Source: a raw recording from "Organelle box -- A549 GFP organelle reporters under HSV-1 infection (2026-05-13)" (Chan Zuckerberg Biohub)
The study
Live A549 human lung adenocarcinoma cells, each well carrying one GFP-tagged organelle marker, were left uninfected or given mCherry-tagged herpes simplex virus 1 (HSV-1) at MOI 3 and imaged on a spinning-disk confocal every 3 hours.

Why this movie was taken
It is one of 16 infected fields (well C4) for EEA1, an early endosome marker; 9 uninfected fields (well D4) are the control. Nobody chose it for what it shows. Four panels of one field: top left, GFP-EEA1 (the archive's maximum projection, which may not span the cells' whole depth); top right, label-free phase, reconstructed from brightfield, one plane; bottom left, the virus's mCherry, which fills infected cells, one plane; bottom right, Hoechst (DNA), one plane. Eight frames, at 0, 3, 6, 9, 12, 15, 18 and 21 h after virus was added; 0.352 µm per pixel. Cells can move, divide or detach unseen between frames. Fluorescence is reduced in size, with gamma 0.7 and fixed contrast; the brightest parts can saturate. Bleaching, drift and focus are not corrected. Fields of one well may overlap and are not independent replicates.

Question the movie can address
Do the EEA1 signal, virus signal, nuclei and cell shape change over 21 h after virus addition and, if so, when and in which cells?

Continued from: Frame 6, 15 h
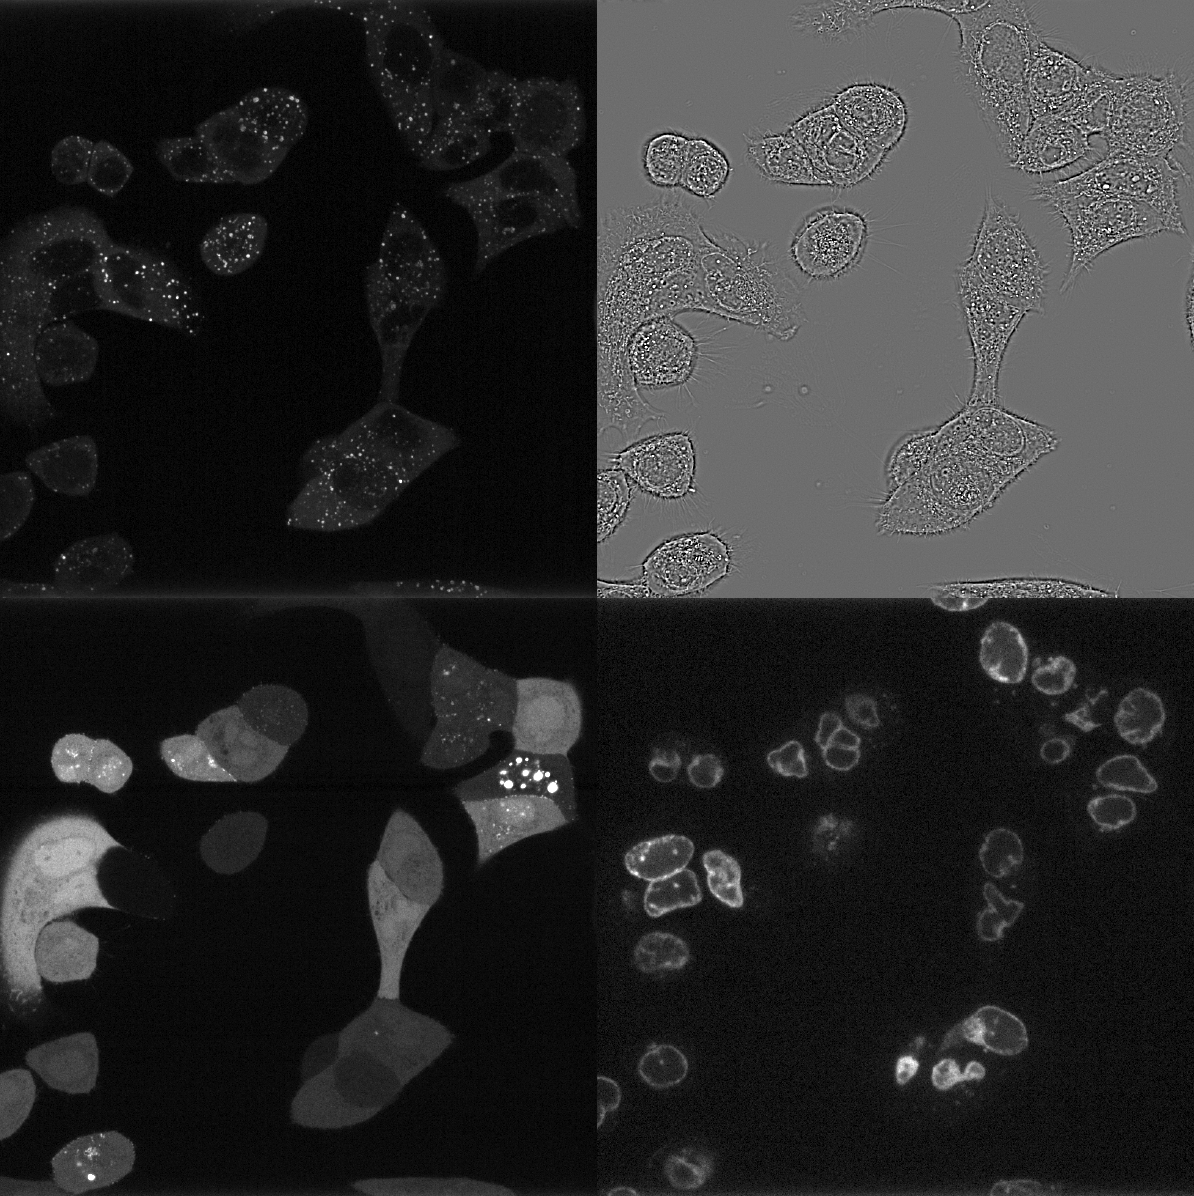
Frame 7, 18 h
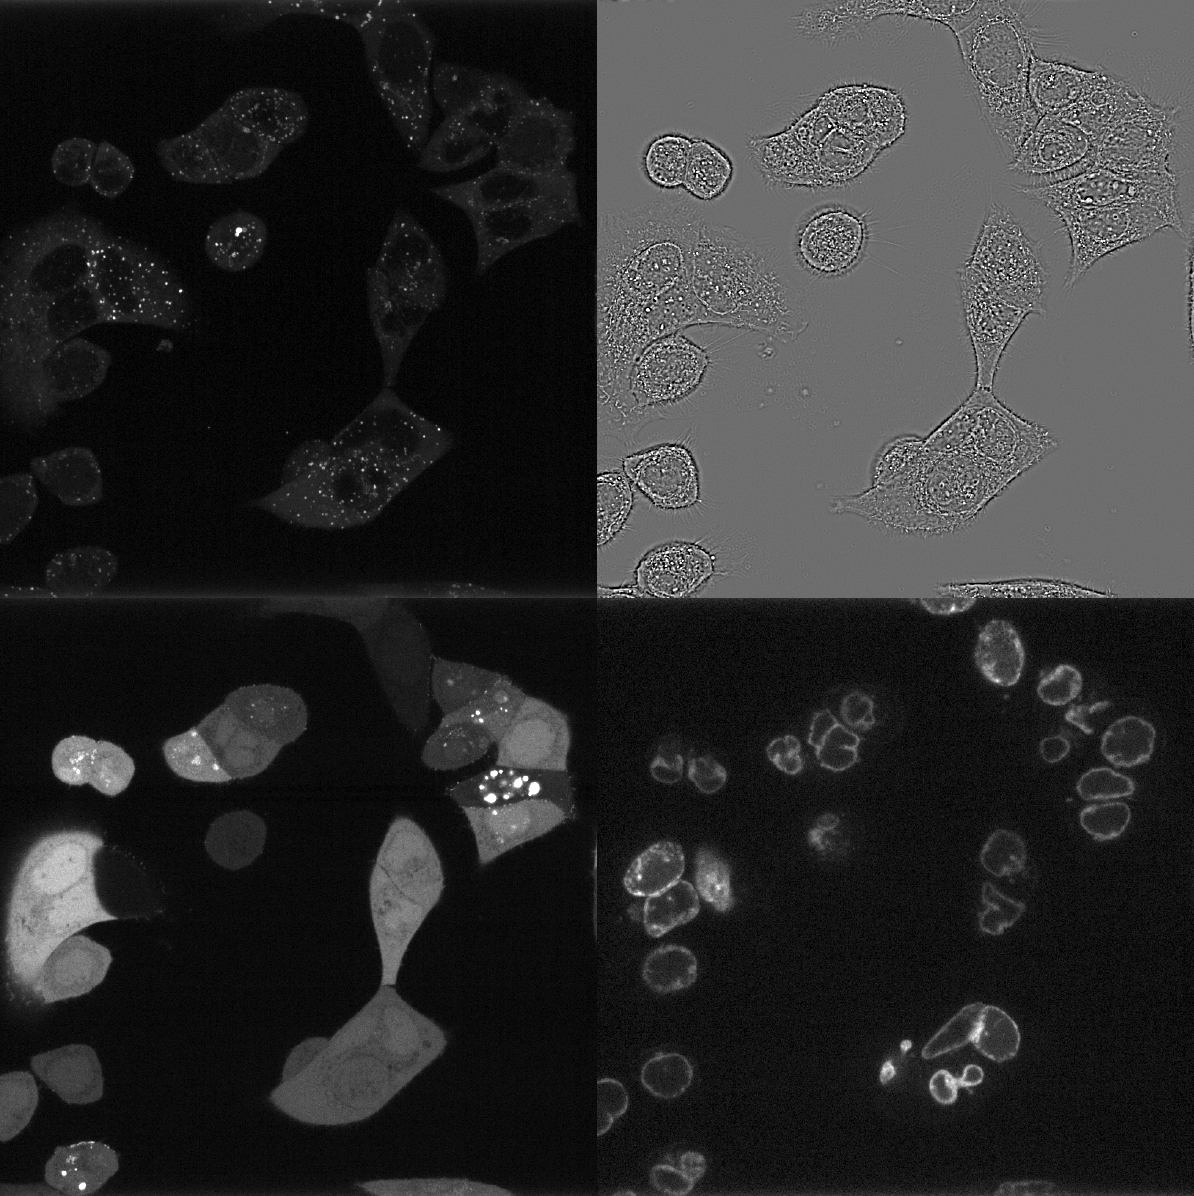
Early endosome loss is following reporter onset in more cells. The upper island's rounded cell, mCherry-positive by 15 h with many bright puncta, now has mostly small, weak ones, which supports the lag. The large lower cell has brightened more recently and remains rich in puncta. The isolated round cell shows another pattern: its scattered endosomes have partly given way to a bright cluster. In other HSV-1-infected cells, early endosomes gather beside the nucleus as virus assembly membranes form (PMC7948757), though rounding could also stack them in projection.

The round profile inside the large lower cell has risen from about half to nearly all of its host's mCherry level, yet its outline remains. Cytoplasm may have mixed after fusion or uptake, or the inner cell may have caught up. Its compact chromatin has opened further into hollow rims, so infection now explains it better than death alone.

In the central-right pair, the dimmer cell has caught up in mCherry, yet a boundary remains, so equal signal need not mean fusion. The upper-right cells again differ almost twofold, arguing against an earlier complete mixing. The left island's faintly positive cell has brightened slightly and keeps bright puncta, with diffusely filled chromatin; focus may contribute to that change.

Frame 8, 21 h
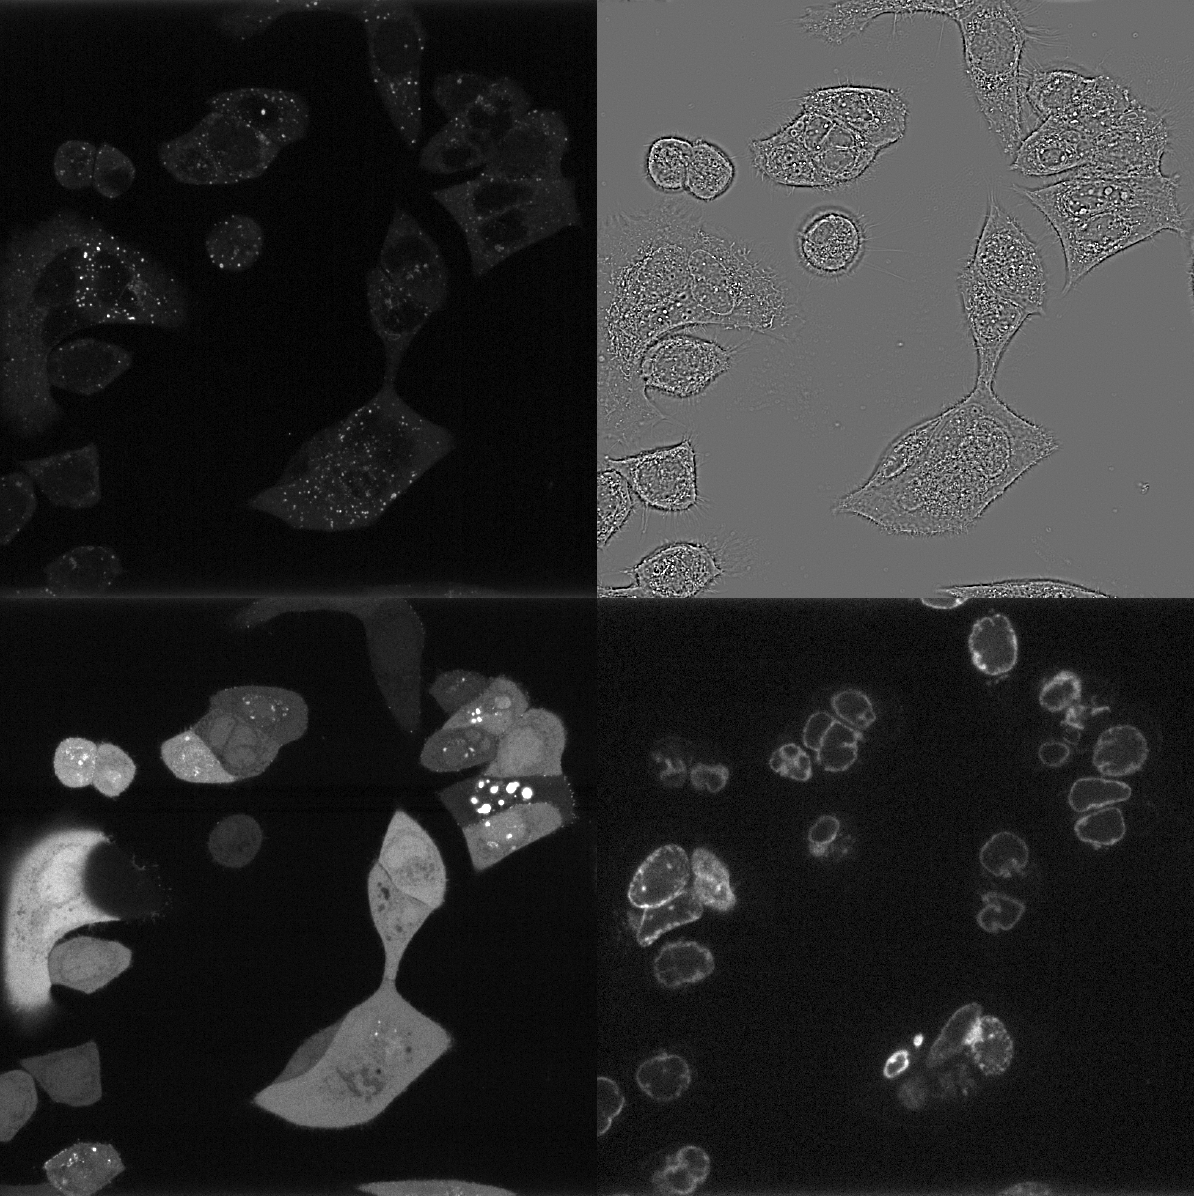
Reporter level and early endosome loss are still not locked together. The large lower cell has gained much more mCherry since 18 h yet remains full of EEA1 puncta, many of them small and weak; their number has changed little since 12 h, though fewer are bright. The upper-island cell lost most of its puncta sooner, so any lag varies between cells. The left island's faintly positive cell still has the brightest puncta beside its depleted neighbour, which fits a late or slow infection.

In the central-right pair, the remaining EEA1 is now gathered beside the nuclei rather than dispersed. The isolated round cell's bright cluster has instead given way to scattered, weaker puncta, so it was transient.

The round profile in the large lower cell has disappeared, leaving irregular mCherry-excluding pockets and faint, blurred Hoechst where it lay. It may have merged or broken down, or moved out of focus. Smaller pockets in the central-right pair are probably vacuoles or swollen organelles. The weakly positive upper cell's nucleus has a clearer rim, fitting ongoing chromatin displacement. Most infected cells remain attached, and the small cell beside the large lower one has flattened, so infection has not produced widespread lysis here.

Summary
Early endosomes recruit EEA1 from the cytosol through Rab5-GTP and PI3P, so GFP-EEA1 puncta report membranes in that sorting state. At 0-3 h, all cells carried scattered puncta and none expressed detectable mCherry. By 6 h the islands had loosened, a few cells expressed mCherry, and some nuclei showed Hoechst rims around dark interiors. From other work, HSV-1 replication compartments expand inside the nucleus and push host chromatin outward (PMC6832731), which fits these rims. Some appeared in barely positive cells, so the reporter probably lags behind infection. Expression was widespread by 9-12 h and reached the last cells, some only faintly, by 15 h. Resolved puncta fell from about 51 to 12 per 1000 µm² of cell, beginning before most cells were visibly positive. Individual cells differed: the upper-island cell lost most bright puncta by 18 h, while the large lower cell still had many at 21 h. Several cells rounded or retracted, some flattened again, and most stayed attached. Unequal virus dose or timing could explain this staggered course; such variability is known for HSV-1 (PMC6570482).

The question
Yes, with limits on cause. All four features change. Virus signal appears at 6 h and spreads through 15 h. Nuclear rims appear at 6 h and are widespread by 12 h; two uninfected fields show no such change. Retraction starts by 6 h, including in mCherry-negative cells: cell cover falls from 65% to 40% of the field, while uninfected cover rises. EEA1 puncta fall similarly in two other infected fields (58 to 11 and 48 to 9 per 1000 µm²) but hardly change in the uninfected ones (61 to 60 and 56 to 53), so bleaching does not explain the loss. Within the field, the left island shows the link best: a cell with no or faint mCherry keeps bright puncta beside a strongly positive, depleted neighbour. Fields share one well per condition, so a well effect is not excluded. The movie cannot separate endosome loss from EEA1 release or reduced GFP-EEA1 synthesis.

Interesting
1. In the lower cluster, a round profile with compact chromatin lay within a brighter cell that held two rimmed nuclei. Its mCherry rose from about half the host's at 15 h to nearly equal at 18 h, and by 21 h the profile was gone, leaving dark pockets. Fusion, engulfment or simple overlap could explain this; my confidence in any one is low. Membrane-labelled z-stacks every few minutes would distinguish them.

2. One dim right-edge cell builds mCherry bodies inside its rimmed nucleus: specks at 9 h, about 3 µm across at 12 h and 4 µm by 18-21 h, matching dense bodies in phase. Their nuclear place is clear; their nature is not. They could be aggregated reporter, viral protein assemblies or condensates. Smaller nuclear bodies appear in other cells. Staining for ICP8 and capsid protein, with photobleaching recovery, would separate these.

3. The left-island cell beside a strongly positive neighbour became detectably mCherry-positive only at 15 h and stayed very dim. It may have been infected late, received little virus, or restrained viral expression. ICP4 staining and viral DNA FISH would distinguish these, with interferon-response markers testing for resistance.

